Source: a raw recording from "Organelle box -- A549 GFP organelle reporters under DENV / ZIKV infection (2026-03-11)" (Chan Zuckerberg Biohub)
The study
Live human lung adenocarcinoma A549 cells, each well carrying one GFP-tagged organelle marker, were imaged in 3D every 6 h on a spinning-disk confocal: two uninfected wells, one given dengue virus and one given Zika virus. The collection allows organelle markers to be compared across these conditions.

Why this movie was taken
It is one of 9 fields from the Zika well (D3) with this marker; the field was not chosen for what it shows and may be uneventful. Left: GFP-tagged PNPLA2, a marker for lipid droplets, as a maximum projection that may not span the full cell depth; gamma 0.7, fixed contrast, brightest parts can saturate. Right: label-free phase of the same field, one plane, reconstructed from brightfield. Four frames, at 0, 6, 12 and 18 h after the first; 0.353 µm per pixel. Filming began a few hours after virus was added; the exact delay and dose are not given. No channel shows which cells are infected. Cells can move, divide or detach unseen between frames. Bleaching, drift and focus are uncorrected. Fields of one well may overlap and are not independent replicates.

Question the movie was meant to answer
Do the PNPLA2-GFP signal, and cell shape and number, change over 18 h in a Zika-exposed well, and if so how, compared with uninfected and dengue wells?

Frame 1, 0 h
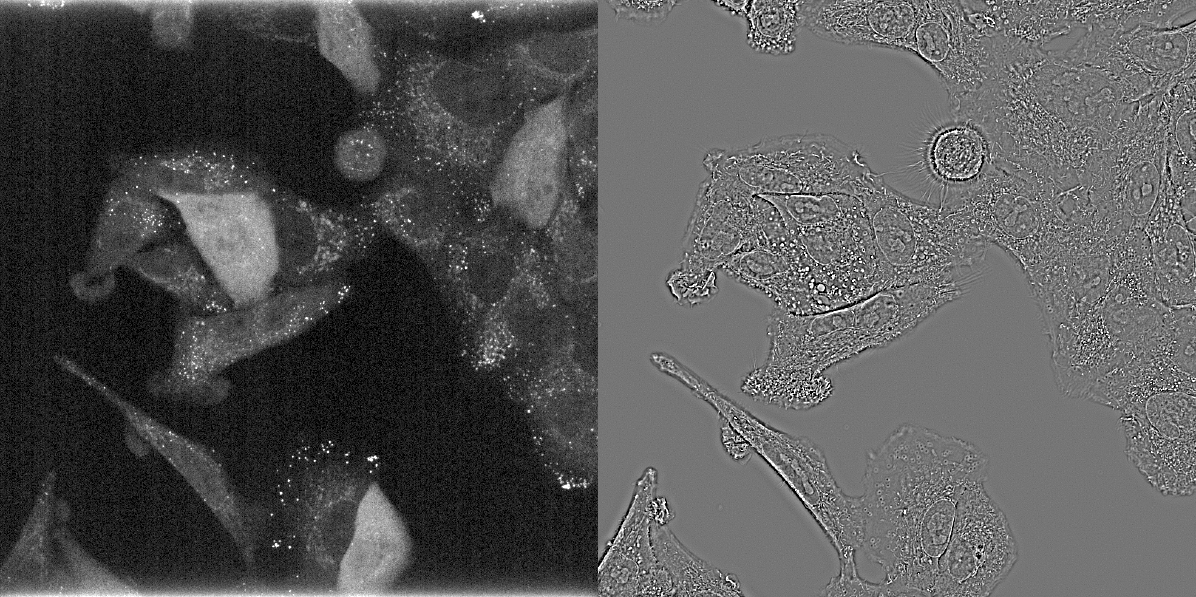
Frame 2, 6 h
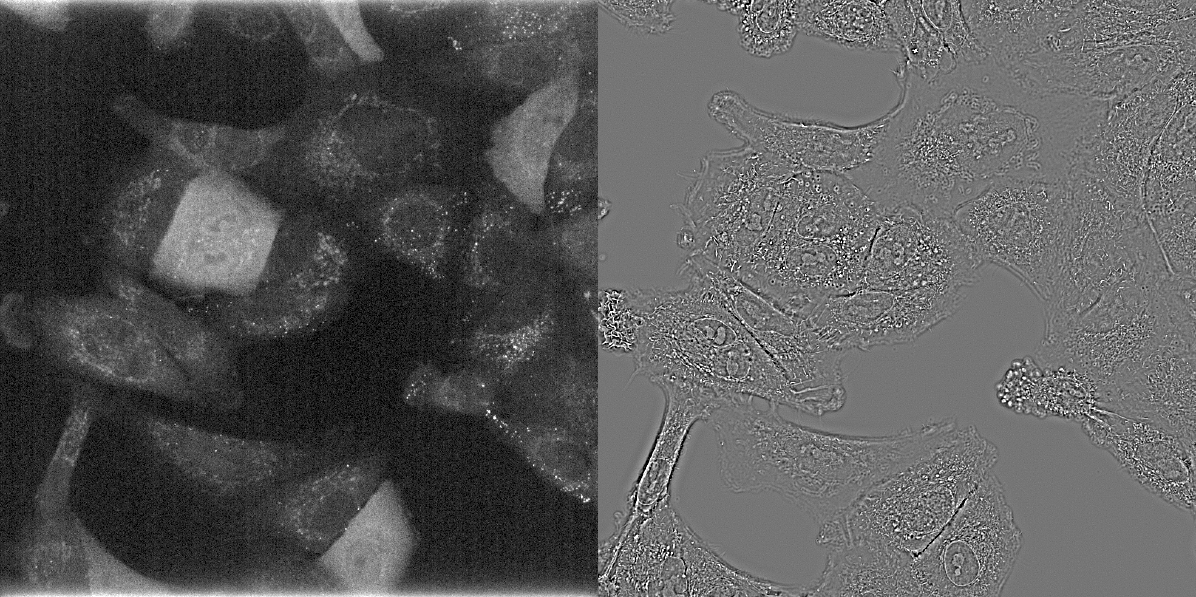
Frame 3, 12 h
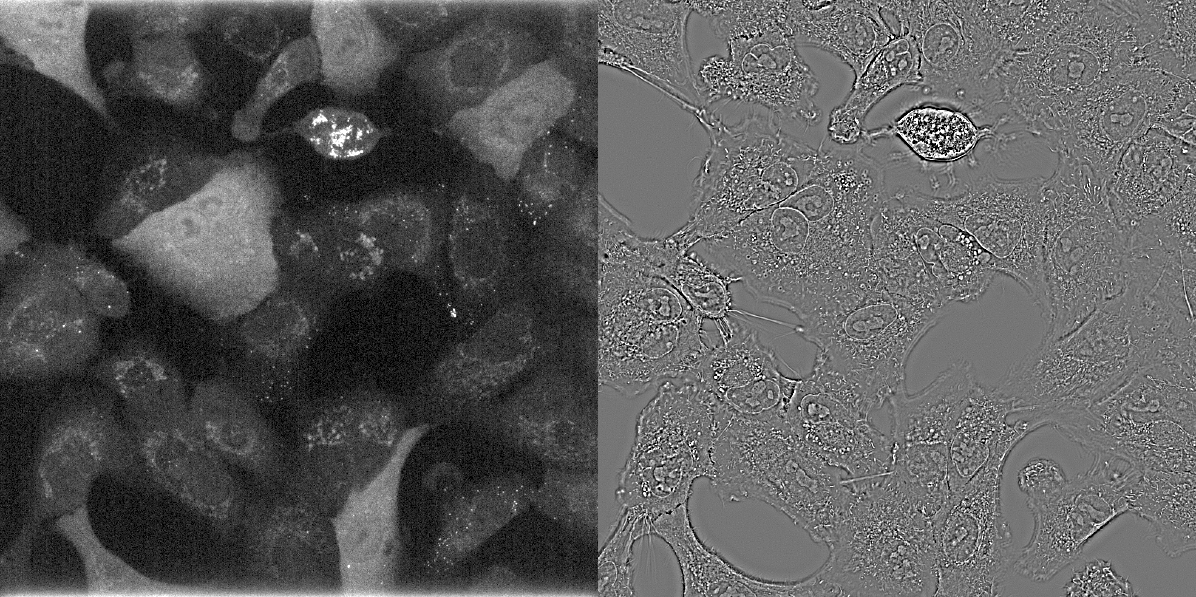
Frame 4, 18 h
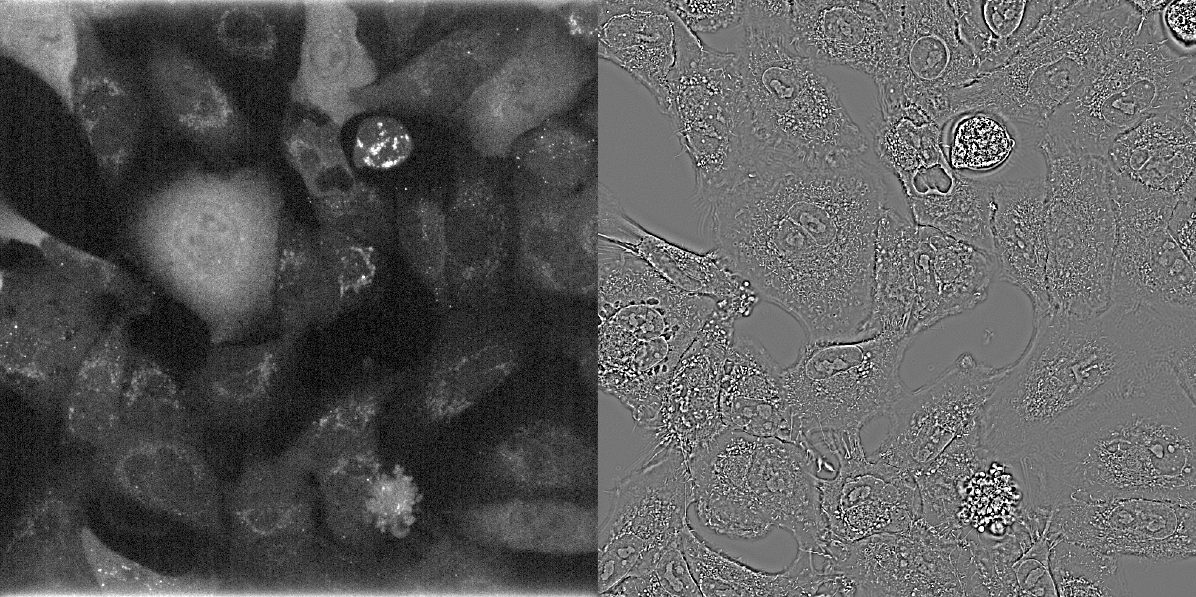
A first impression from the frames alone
Bright PNPLA2 puncta fall by more than half per cell area in the first 6 h, then decline slowly. Seen: sharp puncta common at 0 h are sparse at 6 h, in both the sheet and the island. The earlier counts give about 23, 9, 7 and 5 per 1000 µm² of cell area at 0, 6, 12 and 18 h. Typical cell signal hardly changes and surviving puncta stay narrow, so bleaching or blur alone fits poorly. Inference: droplets could be consumed by lipolysis or lipophagy, or lipase could leave intact droplets for ER or cytosol. The early, front-loaded timing could also reflect recovery from medium change, serum or lipid depletion, or crowding. One uninfected field also halved while another held steady, so a viral cause is open.

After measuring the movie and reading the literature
Bright lipid-droplet enzyme spots thin in Zika well
In three of three fields from one Zika-exposed well, bright spots of a fat-droplet enzyme fell by about 40-50% per cell area in six hours, against 6-18% in two uninfected fields, but spreading cells explain part of this and the cause is untested.

First, what was not tested: infection of any cell, droplet lipid itself, and depth outside the projection. The cause is therefore open.

PNPLA2 (ATGL) is a lipase that sits on lipid droplets, so sharp GFP spots mark droplets that carry it. In this Zika-well field such spots are common at 0 h, often at flat cell edges, and plainly fewer at 6 h. A fixed detector gives 31, 15, 14 and 10 per 1000 µm² at 0, 6, 12 and 18 h, with the same trend on a phase-based area. The first fall is 40 to 63% by threshold. Area growth of 40% explains part; raw counts fall 487 to 331. The sheet and bottom pair lose spots outright, whereas the island's raw count holds (100 to 108) while its area grows, except for its brightest spots.

Uniform bleaching would need 40% dimming, but diffuse signal falls about 3% by 6 h. Blur would nearly double spot width, though width is measured only on detected spots. Injected bright spots are found equally well. A slab missing basal droplets remains possible. Dimming of the spots alone by 40% would match every threshold, so less enzyme per droplet fits as well as fewer droplets. In one cell, by eye, edge spots and matching refractile rings both disappear from the edge, which favours droplet loss or movement there; phase counts could not extend this.

By 6 h density falls to 0.49, 0.59 and 0.61 in three of three Zika fields, with separate bootstrap ranges, and to 0.82 and 0.94 in the two uninfected fields and 0.80 in the dengue field, with overlapping ranges. Raw counts fall clearly in only two of three Zika fields. By 18 h the dengue field reaches 0.38, but ZIKV_8 (0.59) is like uninfected2_3 (0.62). The three Zika fields share one well, the main field began highest, and inoculum handling is unrecorded. I put a viral contribution at 35-40%. Residual spots at 18 h are wider in four of four virus fields than in two uninfected ones; a shift to ER-like signal is an inference.

The record reports no result. Droplet loss under Zika is known in Huh-7 at 24 h (PMC7381349), with a live rise, perinuclear movement and fall (PMC12645520) and lipophagy (PMC9667116); others see increases. What remains new is the cell line, marker and 6 h sampling. Blind counts of all 35 fields, replicate wells with matched handling, antigen and neutral-lipid stain would decide it.

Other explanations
Probabilities are for the main cause of the fall and may overlap.
1. Medium, serum or inoculum handling, then recovery (30%). For: front-loaded timing; could also give the difference between wells. Against: uninfected1_8 nearly flat, if it was handled alike, which is not recorded.
2. Crowding or spreading dilution (15% as main cause; certainly contributes). For: area rises 40% in the main field; ZIKV_8 and island raw counts barely change. Against: main and ZIKV_0 raw counts fall by about 30%; uninfected1_8 area grows 63% while density stays at 0.88.
3. Focus or projection-slab shift (10%). For: haze rises at 6 h in all six fields; basal edge droplets could leave the slab with no change in width. Against: uninfected1_8 has the haze and no comparable loss; injected spots are found. Not excluded, since the raw stack is unavailable.
4. Uniform bleaching (under 5%). Diffuse signal falls about 3% at 6 h and 11-15% by 18 h; about 40% would be needed.
5. Less PNPLA2-GFP on intact droplets (20-25%). For: dimming of spots by 40% fits all three thresholds; detected-spot height falls; virus frames at 18 h have wider residual spots (0.56-0.63 µm in 4 of 4 virus fields, 0.50-0.52 in 2 of 2 uninfected), which may be ER-like signal. Against: in 1 lamella the refractile rings also go. Field-wide phase dots cannot decide it.
6. Blue-light effect of imaging (low). Reported in A549 with oleate and hours of LED light (PMC12838999). Equal lighting of all wells, presumed, would not explain the difference between wells.

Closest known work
Nearest: PMC7381349 (opened). Zika lowers lipid-droplet number per infected Huh-7 cell at 24 h, LipidTOX with E-protein stain, n=16 cells per condition. Same: fewer droplets after Zika. Differs: fixed liver cells, neutral-lipid dye, infected cells identified, no time course.
PMC12645520 (opened): live Zika-infected Huh7, early rise, perinuclear movement, then fall within 24 h; AUP1 needed for turnover. Differs: BODIPY, Huh7; no rise seen here, but filming starts hours after virus.
PMC9667116 (opened): Zika lipophagy through AMPK-ULK1 and smaller droplets in Huh7 at 24 h; ATGL protein unchanged. No PNPLA2 imaging seen in the passages read.
Opposite direction: PMC10199480 (opened), MDCK, droplets up at 24-48 h (12 h p=0.07); PMC8280141 (opened), astrocytes at 8 h, Zika 3.9-fold and dengue 5.3-fold up.
Reviews of both directions: PMC9604050, PMC7662613 (opened). Rival: PMC12838999 (opened). PMC3185800, abstract only: dengue autophagy depletes droplet triglyceride.
Left as new: only the cell line (A549), the marker (PNPLA2-GFP) and the 6 h live sampling; no such time course was found in ten searches.

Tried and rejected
Phase-dot counts as a label-free droplet count: fell at 6 h in 5 of 6 fields, including uninfected1_8 where GFP density did not, so not used. Template matching of phase rings: zero matches even where rings are visible; failed its positive control, so ring loss rests on one cell by eye. Uniform bleaching and whole-field blur: argued against by simulation. Crowding alone: argued against by uninfected1_8, but not for ZIKV_8 or the island. Not run: injection of faint spots, peripheral against perinuclear counts, a matched-baseline test for return to the mean, and the four unopened movies (the limit of five was reached). Not possible here: z-stacks, lipid dye, viral antigen.

